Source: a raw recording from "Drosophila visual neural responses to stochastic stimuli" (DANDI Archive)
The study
The authors image neurons of the motion-detection circuit in the optic lobe of living fruit flies viewing visual stimuli, and alter ion channel expression in single cell types to ask how the timing of inputs to the direction-selective T4 and T5 cells relates to speed tuning.

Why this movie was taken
It is one of many recordings made to measure the responses of individual cell types, with and without manipulation. This is a control female fly (Mi1_GC6f), no manipulation listed. Mi1 neurons, excitatory medulla inputs to T4, express GCaMP6f (brighter when calcium rises), imaged by two-photon microscopy (930 nm). One greyscale fluorescence panel; no structure is labelled. The clip is an excerpt, 0 to 59.69 s, 195 frames, each averaging 4 raw frames at a stated 13 Hz (about 0.31 s per frame; the file's series header says 3 Hz, taken to be an error), so faster changes are blurred. Smoothed by 1 px, fixed contrast, enlarged 2x; apparently already motion-corrected, so black margins or jumps may occur; bleaching is uncorrected. Horizontal stripes or uniform flicker are probably stray stimulus light. What was shown during the clip is not stored; scale and orientation are unknown. The clip was not chosen for its content and may be uneventful.

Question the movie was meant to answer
Does Mi1 calcium change over time during a visual-stimulus session in an unmanipulated fly, and if so where and how quickly?

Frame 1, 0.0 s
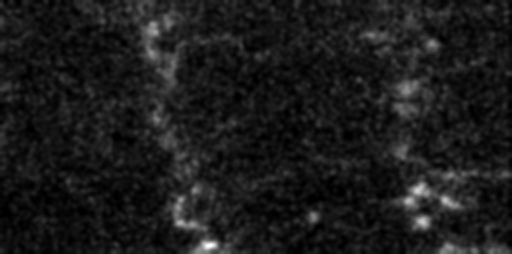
Mi1 neurons are columnar cells of the fly's medulla, roughly one per visual column. Each sends a single neurite inward from its cell body and branches in layers M1, M5 and M9-10. From other work, L1 releases glutamate onto Mi1 through inhibitory GluClα receptors; when light increases, L1 hyperpolarizes, that inhibition lifts and Mi1 depolarizes. GABA acting through Rdl receptors also shapes this ON response, and Mi1 keeps responding when it alone loses GluClα, so L1 is not the whole story (PMC6845231). Calcium then enters, and Mi1 excites T4 dendrites in M10 with acetylcholine. T4 compares this fast central input with differently timed neighbours, so Mi1's response kinetics should help set which speeds T4 prefers. This control fly shows how Mi1 calcium behaves with its normal channels.

Here GCaMP6f outlines two separated bands of Mi1 arbor, one a winding, nearly continuous strand, the other a row of distinct clumps that probably represent the arbors of neighbouring columns. Faint thin processes between them are probably neurites running between layers, and some continue past the clumps. Mi1 cell bodies lie outside M1, and dim rounded profiles lie beyond the strand, so the strand is probably the M1 arbor and the clumps M5; the T4-contacting arbor in M9-10 would then lie outside the field. Most arbors are dim, suggesting low calcium, while a few clumps at one end of each band are brighter. One frame cannot separate activity from denser branches, more indicator or better focus, so this is only a starting reference.

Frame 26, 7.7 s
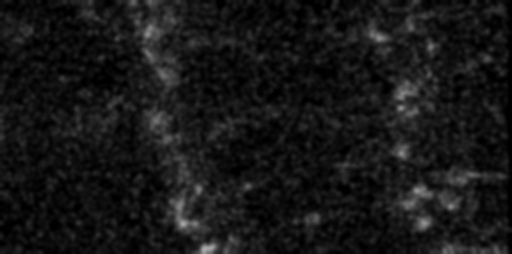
Mi1 calcium probably rose and fell across many columns at once. Within about 1 s, GCaMP6f brightened along both the winding strand and the clumped band, stayed high in the strand until about 2.8 s, and by 3.7 s both were dimmer than at the start. The dark tissue between them did not brighten in step, so stray stimulus light is a poor explanation. A shared change in light on neighbouring columns could do this: brightening would quiet L1, release Mi1 from glutamatergic inhibition and let calcium in through voltage-gated channels, with extrusion and buffering clearing it afterwards. That trigger is a guess, since the stimulus is unknown.

The two bands did not stay matched. At 2.5 s the strand and the paired clump were still bright, while the clumps level with the hooked end of the strand had faded. At 4.9 s the strand brightened again for about a frame, almost to its first level, and the clumps hardly changed; at 6.5–7.1 s those hook-level clumps were bright again while the strand was dim. Arbors in different layers may handle calcium differently, but the clumps also change shape slightly, so small focus shifts could contribute to all of these changes. By 7.7 s the strand is slightly below its starting level, and the clumps level with its hooked end are dimmer.

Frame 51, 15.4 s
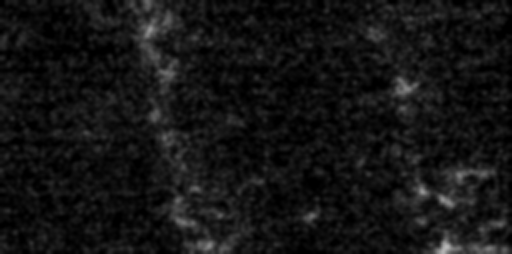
Mi1 calcium probably rose again, this time mainly in the winding strand. The strand was dim at 10.2 s, then brightened along most of its length by 11.7 s, together with a thin process leaving it toward the other band. A joint rise in neighbouring columns fits a shared light input releasing them from L1 inhibition, though the stimulus remains unknown. The dark tissue stayed dark, so faint stray-light stripes cannot explain it.

The fall differed between columns: the hooked end was back near its earlier level by 12.3 s, within about 0.6 s, while the opposite end was still elevated at 13.2 and 14.2 s and near its earlier level by 15.4 s. GCaMP6f usually decays in under a second, so in those slower columns calcium entry probably persisted or recurred rather than ending after one brief pulse.

The clumped band changed far less at 11.7 s, which supports layer-specific calcium signals within Mi1, perhaps from different channels or local inputs. Its clumps later change shape and some fade, so tissue movement or focus drift probably contributes there.

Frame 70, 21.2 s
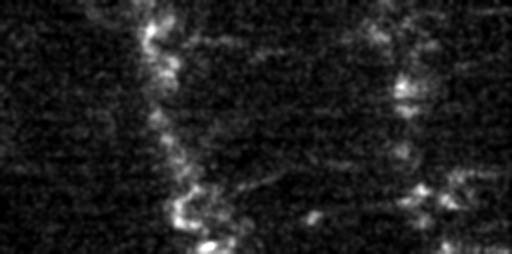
Mi1 calcium stayed low for about 5 s, then probably rose across many columns together. The strand was dim through 20.3 s, but by 21.2 s it was bright along its whole visible length, so the rise took under about 1 s. Several clumps in the other band and thin processes between the bands brightened too, suggesting that depolarization spread through whole Mi1 cells and opened calcium channels in several layers. The intervening tissue brightened little, so stray light is insufficient, though a brief focus shift could sharpen some arbors.

The strand's rise is larger than the clumps', but their joint response weakens my earlier case for layer-specific signalling at 11.7 s. The clumps' partial recovery from 16.3 s, without the strand, came with shape changes and may be movement.

Similar rises near 1, 11.7 and 21.2 s hint at a repeating light input about every 10 s, relieving L1 inhibition each time. That rhythm is still a guess.

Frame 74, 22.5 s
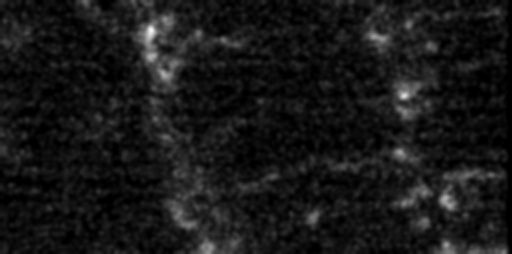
Mi1 calcium peaked and was then cleared within about a second in many columns. GCaMP6f was brightest at 21.5 s along the winding strand and in several clumps, and by 22.5 s the middle of the strand had nearly returned to its dim state. Calcium channels probably closed as the cells repolarized, perhaps because L1 inhibition returned, while pumps and buffers removed free calcium. This fall is close to the indicator's own decay, so calcium itself may have dropped faster. It is quicker than the fall at one end of the strand after 11.7 s, so that input probably lasted longer or recurred.

Neighbouring columns did not recover together: the middle of the strand and the hooked arbor were fading by 21.8 s and had lost about half their signal by 22.2 s, while the arbors at the end opposite the hook stayed at their peak until then, although saturated spots could hide a small fall there. Their inputs may have differed in strength or timing. Several clumps dimmed less than the middle of the strand, and a neurite between the bands stayed visible as the strand faded, so global dimming is unlikely, though the motion-correction margin at 22.5 s shows that the tissue shifted slightly.

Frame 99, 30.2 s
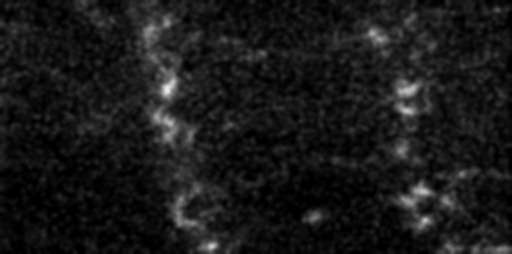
Mi1 calcium finished falling, stayed low with one brief local rise, then probably rose again in a subset of columns. The arbors at the end of the strand that recovered last stayed partly elevated until about 24.3 s and were dim by 24.9 s, lagging the middle by nearly 2 s. That is longer than GCaMP6f's usual decay, so those columns probably kept receiving input or were released from L1 inhibition for longer. At 27.1 s the hooked arbor and the spot at its tip brightened sharply for a single frame, with the rest of the strand rising less and the dark tissue unchanged; this may be a short, local calcium entry, although the arbors sharpened too.

Between 28.9 and 30.2 s, arbors in the middle of the strand brightened more than threefold, while a neighbouring stretch and the hooked arbor stayed dim. Adjacent columns therefore probably received different inputs, as a patterned stimulus would produce. Several clumps brightened too, but also sharpened, and the long neurite between the bands did not brighten, so a focus shift may contribute.

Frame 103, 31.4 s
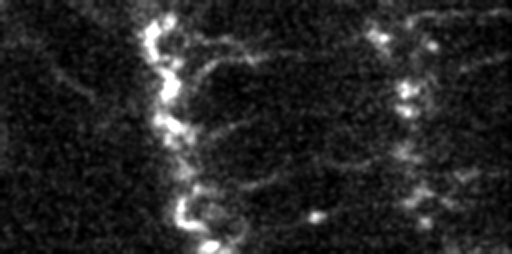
Mi1 calcium rose strongly across the columns, probably as a shared light input released them from L1 inhibition and opened their calcium channels. The strand was dim at 30.8 s; two mid-strand arbors were bright by 31.1 s, and nearly the whole strand followed by 31.4 s. Neighbouring columns thus differed by about one frame, perhaps because a patterned or moving input reached them at different times, or because some responded more weakly at first.

Neurites leaving the strand brightened with it, on the side facing the clumps and, more faintly, on the outer side where the cell bodies probably lie, so depolarization probably spread through whole cells. The clumps responded unevenly: those level with the far end and middle of the strand more than doubled, while those level with the hooked end barely changed. Calcium therefore probably rose in both layers of the same columns, with the hook-level clumps an exception that layer-specific entry or a focus shift could explain.

The increase I reported at 30.2 s had largely faded before this rise, so it was probably separate, or partly focus. Timed from here, rises at about 11.7, 21.2 and 31.1 s strengthen the case for an input repeating roughly every 10 s.

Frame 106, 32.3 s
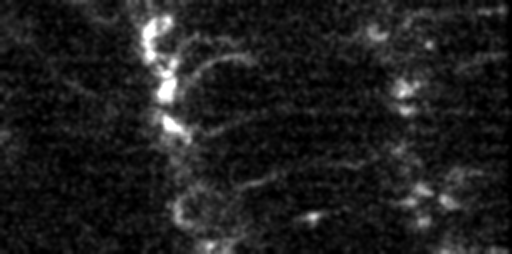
Mi1 calcium is now being cleared in some columns while it stays high in others. In the strand, the hooked arbor and its neighbours toward one end dimmed steadily from 31.4 s and were faint by 32.3 s, while arbors from mid-strand to the other end stayed bright, although display saturation could hide a partial fall there. In the fading columns, L1 inhibition probably returned, calcium channels closed, and pumps and buffers removed calcium. A fall over about 0.9 s is close to GCaMP6f's own decay plus a brief tail of entry. The bright columns probably still receive drive, as a patterned or moving stimulus could provide, or they started from a higher peak.

A neurite beside the fading arbors stayed visible, so wholesale focus loss is unlikely. The clumps did not follow the same pattern: those level with the still-bright part of the strand had already lost about a third to a half of their signal, while those level with the fading hooked arbor changed little. The clumped layer may therefore clear calcium sooner than the strand in the same columns, but clump shapes also changed, so small tissue shifts may contribute.

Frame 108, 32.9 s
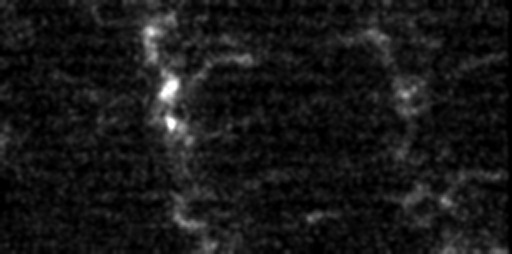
Mi1 calcium is probably now being cleared in most of the columns that had stayed high, with drive persisting longest in two mid-strand columns. The arbors at the far end of the strand dimmed sharply by 32.6 s and further by 32.9 s, as expected if L1 inhibition returned and calcium entry stopped; the fall fits GCaMP6f's own decay. Two mid-strand arbors kept bright, smaller cores, although display saturation could hide part of their decline.

After the 21.2 s rise the middle faded first and an end stayed bright; here the middle outlasts both ends. A changing order suggests that input to each column, rather than a fixed difference in calcium clearance, sets how long a response lasts.

The clumps dimmed too, but they also changed shape and a thin process appeared linking them, while the long neurite between the bands faded. The tissue therefore probably shifted in depth, so not all of this dimming is calcium.

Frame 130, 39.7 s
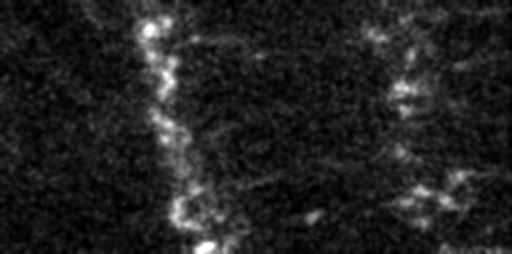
Mi1 calcium stayed high longest in the two mid-strand columns, then fell before a new rise recruited most of the strand. Their arbors remained bright to about 36 s, nearly 5 s after the response began, far outlasting GCaMP6f's usual decay, so calcium entry probably persisted or recurred. They then declined gradually, reaching less than half their peak by 36.6–36.9 s. The curved neurite beside them faded closely in step, as it would if both belong to one or two Mi1 cells clearing calcium together, although a depth shift dimming both cannot be excluded. A partial rise of the strand, its hooked end and some clumps followed at 37.2–37.8 s.

The strand was dim at 38.5 s, partly recovered by 39.1 s, and between 39.4 and 39.7 s brightened strongly along most of its length, including both ends. The two former hot spots no longer stood far above the rest. Many columns probably depolarized together as L1 inhibition lifted. The clumps brightened less, mainly the paired clump and its neighbours away from the hooked end, suggesting calcium entry in both layers, although some focus recovery is likely. The interval of about 8–9 s since 31.1 s fits only a loose rhythm.

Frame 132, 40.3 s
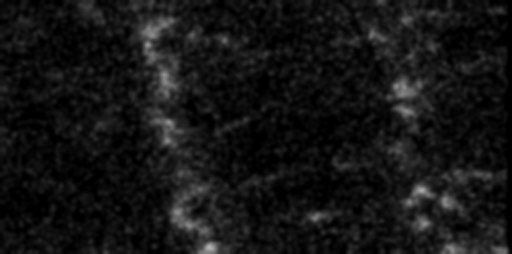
Mi1 calcium is probably falling in most columns. From mid-strand to the hooked arbor and beyond, the strand was already dimmer at 40.0 s, while the arbors toward the opposite end stayed bright for one more frame before fading by 40.3 s. A fall over about 0.6 s is close to GCaMP6f's own decay, so calcium entry may have stopped abruptly, perhaps as L1 inhibition returned, while pumps and buffers removed free calcium. So early after the rise, I cannot say whether the input has ended or only paused.

The clumps fell less: the paired clump kept much of its signal, and others sharpened again after dimming at 40.0 s. That could mean slower calcium handling in that layer. However, different neurite segments came into view, a motion-correction margin appeared and the surrounding tissue darkened slightly, so a depth shift and less stray light probably exaggerate the strand's fall.

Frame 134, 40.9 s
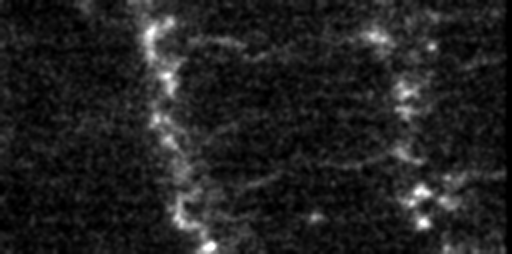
Mi1 calcium probably rose again in both bands, with some refocusing adding to the change. At 40.6 s the strand was only slightly brighter, and its surroundings had brightened too. By 40.9 s the strand's arbors, most clumps and the neurites between them had brightened within one frame, the strand by about half and the brightest clumps to near their strongest level so far, while the dark tissue became slightly darker; stray light therefore cannot explain it. A shared release from L1 inhibition, with depolarization spreading through whole cells, would brighten all these compartments. The arbors also look crisper and new neurite segments appear, so part of the rise may be tissue returning to the imaging plane.

This rebound weakens my 40.3 s reading: either that dip was partly a depth shift within one response, or two inputs came about 1.2 s apart. The second rise falls 9.8 s after the one at 31.1 s, in line with the earlier spacing of roughly 10 s.

Two fine processes now span much of the gap from strand to clumps, supporting the view that both bands are arbors of the same columnar Mi1 cells in different layers.

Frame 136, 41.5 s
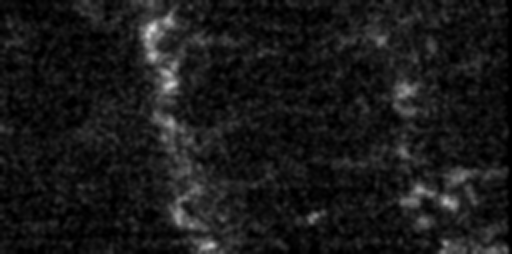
Mi1 calcium is probably falling in many columns, though the tissue is also shifting in depth again, so the size of the fall is uncertain. By 41.2 s the clumps had lost much of their signal, as had the strand from its middle to the end nearest the brightest clumps. The arbors at the strand's opposite end held on for that frame and dimmed modestly by 41.5 s. Repolarization closing calcium channels, followed by extrusion, could produce a decline over about 0.6 s, close to GCaMP6f's own decay.

Clearance alone does not explain the clumps. One kept its brightness while its immediate neighbours faded, and a process beside it strengthened at 41.2 s before weakening again. The neurites between the bands mostly faded too, so some arbors probably left the imaging plane as others entered it.

At 40.3 s the strand fell more than the clumps; now the clumps fall more. That reversal weakens my suggestion of slower calcium handling in the clumped layer.

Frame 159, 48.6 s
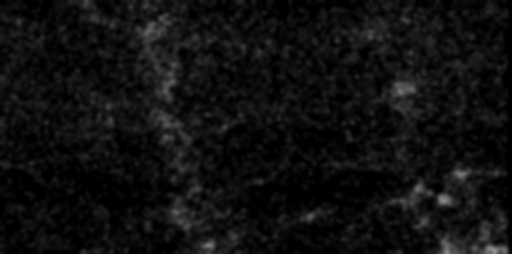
Mi1 calcium stayed up in the strand for over a second more, then cleared, and a separate strong rise followed in a few clumps. The mid-strand arbors brightened slightly again at 41.8–42.5 s and the strand as a whole held until 42.8 s, about 2 s after the 40.9 s rise; by 43.1 s it had fallen sharply, and it was dimmest at 46.2 s. Input therefore probably persisted for about 2 s before L1 inhibition returned, though depth shifts may have shaped the decline.

Between 43.7 and 44.3 s the clumps at the edge of the imaged region brightened nearly threefold, to saturation, then faded over about 1.5 s, while the strand and the other clumps stayed dim. A few cells probably admitted calcium alone, from a local light input or spontaneously. Because only the margin of these arbors is in view, tissue moving in could contribute, but no comparable sideways shift is evident elsewhere.

By 47.4 s two neighbouring mid-strand arbors were clearly bright, the hooked arbor less so, and the stretch between them stayed dim. The surrounding tissue brightened slightly too, but such an unequal rise suggests local release from L1 inhibition. The arbors sharpened as they brightened, so a focus shift may contribute. By 48.6 s they were dim again.

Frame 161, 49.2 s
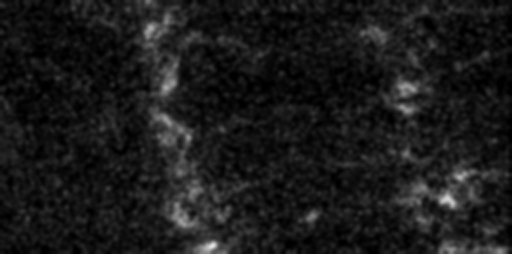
Mi1 calcium shows no clear broad response here, only a small rise from an unusually dim moment. The strand was dim and diffuse at 48.9 s; by 49.2 s arbors along its whole visible length had brightened, but only to about half the level of the 39.7 s rise and within the range of its usual moment-to-moment variation. Brief, weak release from L1 inhibition could do this, yet the evidence for it is thin.

Part of the change is probably refocusing. The arbors sharpened, the paired clump resolved into two cores, and a curved neurite leaving the strand appeared while segments visible at 48.6 s between the bands faded. The clumps also responded unevenly: the paired clump and one of its neighbours brightened, but those at the edge of the imaged region dimmed slightly. Because the rise is small, I would not count it as part of the roughly 10 s rhythm.

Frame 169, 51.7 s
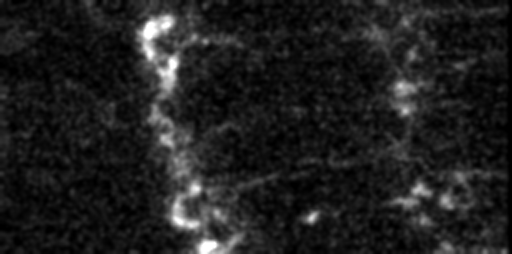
Mi1 calcium stayed low for about 1.5 s, then rose strongly along the strand. The strand was at a diffuse minimum at 50.5–50.8 s, had roughly doubled along its length by 51.1 s and was brighter still at 51.7 s, so calcium entry continued for at least 0.6 s. The columns at the end opposite the hooked arbor rose most, the hooked arbor also rose strongly, and the stretch between them less. A shared release from L1 inhibition with uneven drive per column would explain this. Faint stray-light stripes at 51.4 s had largely gone by 51.7 s, when the strand was brighter, so they are not the cause.

Thin neurites, one reaching most of the way to the clumps, became visible, as spreading depolarization or refocusing could produce. The paired clump roughly doubled and the other clumps changed less, so calcium probably rose in both layers but more in the strand's.

This broad rise began 10.2 s after the one at 40.9 s. The strong rises at about 1.2, 11.7, 21.2, 31.1, 40.9 and 51.1 s are thus 9.5–10.5 s apart, which strengthens the case for an input repeating every 10 s, although a further rise at 39.7 s came early.

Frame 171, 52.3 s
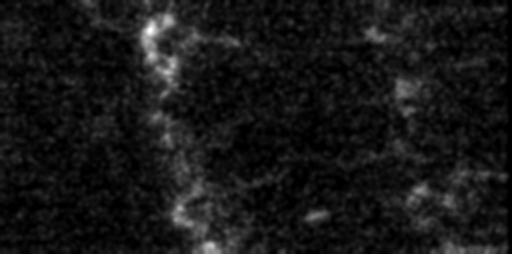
Mi1 calcium is probably being cleared along the strand, within about 0.6 s of the strong rise. The hooked arbor, the bright spot at its tip and the middle columns were already dimmer at 52.0 s, while the arbors at the opposite end held most of their signal until then and dimmed clearly by 52.3 s. That speed is close to GCaMP6f's own decay, so calcium entry probably stopped quickly as L1 inhibition returned, leaving pumps and buffers to remove free calcium.

The neurite leaving the slower end stayed visible, which argues against complete loss of focus there. However, the clumps blurred and changed shape, one small clump brightened, and the surroundings darkened slightly, so a tissue shift probably exaggerates the fall.

The hooked arbor also faded before the opposite end after 31.4 s and at 40.0 s. This weakens my 32.9 s argument against fixed differences between columns: lasting differences in peak size, input or clearance could contribute.

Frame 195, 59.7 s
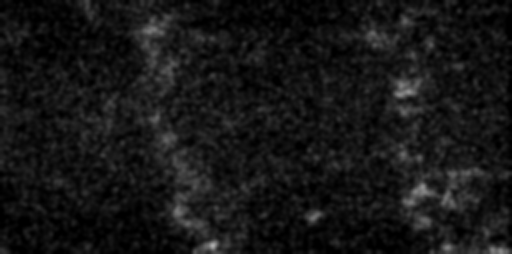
Mi1 calcium cleared along the strand in steps, interrupted by several brief partial rises. The strand was dim at 52.6 s, brightened at 52.9 s mainly at the end opposite the hooked arbor, and fell again by 53.8 s. At 54.2 s the mid-strand columns rose most, followed by weaker, briefer rises at 55.7 and 57.8 s, each gone within about two frames. I was therefore probably wrong at 52.3 s to say calcium entry stopped for good; short, weak releases from L1 inhibition probably recurred, strongest in different columns each time. From other work, Mi1 answers light onset with a peak that falls to a plateau, and GABAergic feedback from C2 cells sharpens and reduces it (PMC13211874), so local circuits could also shape such a tail. The arbors sharpened during some of these rises, so depth shifts may contribute.

The clumps did not fade with the strand: by 59.7 s several were as bright as at 52.3 s or brighter. Bleaching or a general loss of light therefore cannot explain the strand's decline, and calcium handling may differ between layers, although the clumps changed shape too.

No broad rise is evident up to 59.7 s. A repeat after 10 s would begin only near 61 s, so this interval cannot test the rhythm.

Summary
Mi1 neurons carry light-increase signals through single medulla columns to T4. From other work, brightening quiets L1, its glutamatergic inhibition of Mi1 lifts, and Mi1 depolarizes and admits calcium, with GABAergic inhibition also shaping the response (PMC6845231). Here two bands of arbor, probably M1 (the winding strand) and M5 (the clumps) of the same cells, are joined by thin neurites; the T4-contacting layer is probably out of view. In the strand, calcium probably rose across many columns near 1.2, 11.7, 21.2, 31.1, 40.9 and 51.1 s, about 10 s apart, with another broad rise at 39.7 s and smaller or local ones near 4.9, 27.1, 30.2, 47.4 and 52.9–57.8 s. The clumps shared several broad rises, most clearly at 21.5, 31.4 and 40.9 s. Clearance varied: much of the strand faded within about a second after 21.5 s, while two mid-strand columns stayed bright from 31.1 to about 36 s. A few edge clumps rose strongly alone at 44.0–44.3 s. Repeated lifting of L1 inhibition is my guess at the cause. Small depth shifts probably altered some amplitudes.

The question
Yes for change over time, with the cause unproven. Mi1 calcium very probably changed, mainly along the winding strand and less strongly in the clumps. The strand was dim at 30.8 s and bright along nearly its whole length at 31.4 s; it was dim at 50.8 s, brighter at 51.1 s and brightest at 51.7 s, while the dark tissue stayed dark. Rises took about 0.3–0.6 s at their fastest, and falls took about 0.6 s to several seconds. The strand's time course repeated best at 10.0 s (mean correlation between cycles about 0.65, clumps about 0.46), whereas the dark tissue did not (about 0.1). That makes a repeating stimulus likely, but without the stimulus record I cannot say these were visual responses, and the period depends on the stated 13 Hz. Frame averaging and GCaMP6f hide faster kinetics.

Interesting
First, the strand's calcium swung more than the clumps', most clearly at 11.7 and 51.7 s, and after 31.4 s some clumps faded while the strand beside them stayed bright. Mi1 may admit or clear calcium differently in each layer. My confidence is low to moderate, since 21.2 and 40.9 s were shared and focus shifted. Volumetric imaging with a calcium-insensitive reference fluorophore would test it.

Second, neighbouring columns stopped responding at different times. The hooked arbor often faded early, the opposite end late, and after 31.4 s two mid-strand arbors and a curved neurite beside them outlasted all others and declined together, as one or two cells would. Those arbors later stayed somewhat brighter than before 30 s, so either calcium or a small lasting depth change persisted. I am moderately sure the columns differ, less sure why. Repeated full-field flashes, then local ones, would separate cell properties from input.

Third, the 10 s rhythm was regular, but response size varied severalfold between cycles. Different stimulus content, focus or behavioural state could explain that; from other work, octopamine modulates Lawf2 feedback neurons of the medulla during active behaviour (PMC13211874). My confidence in the rhythm is high, in its cause moderate. Recording stimulus timing and leg movement, including in darkness, would distinguish these.

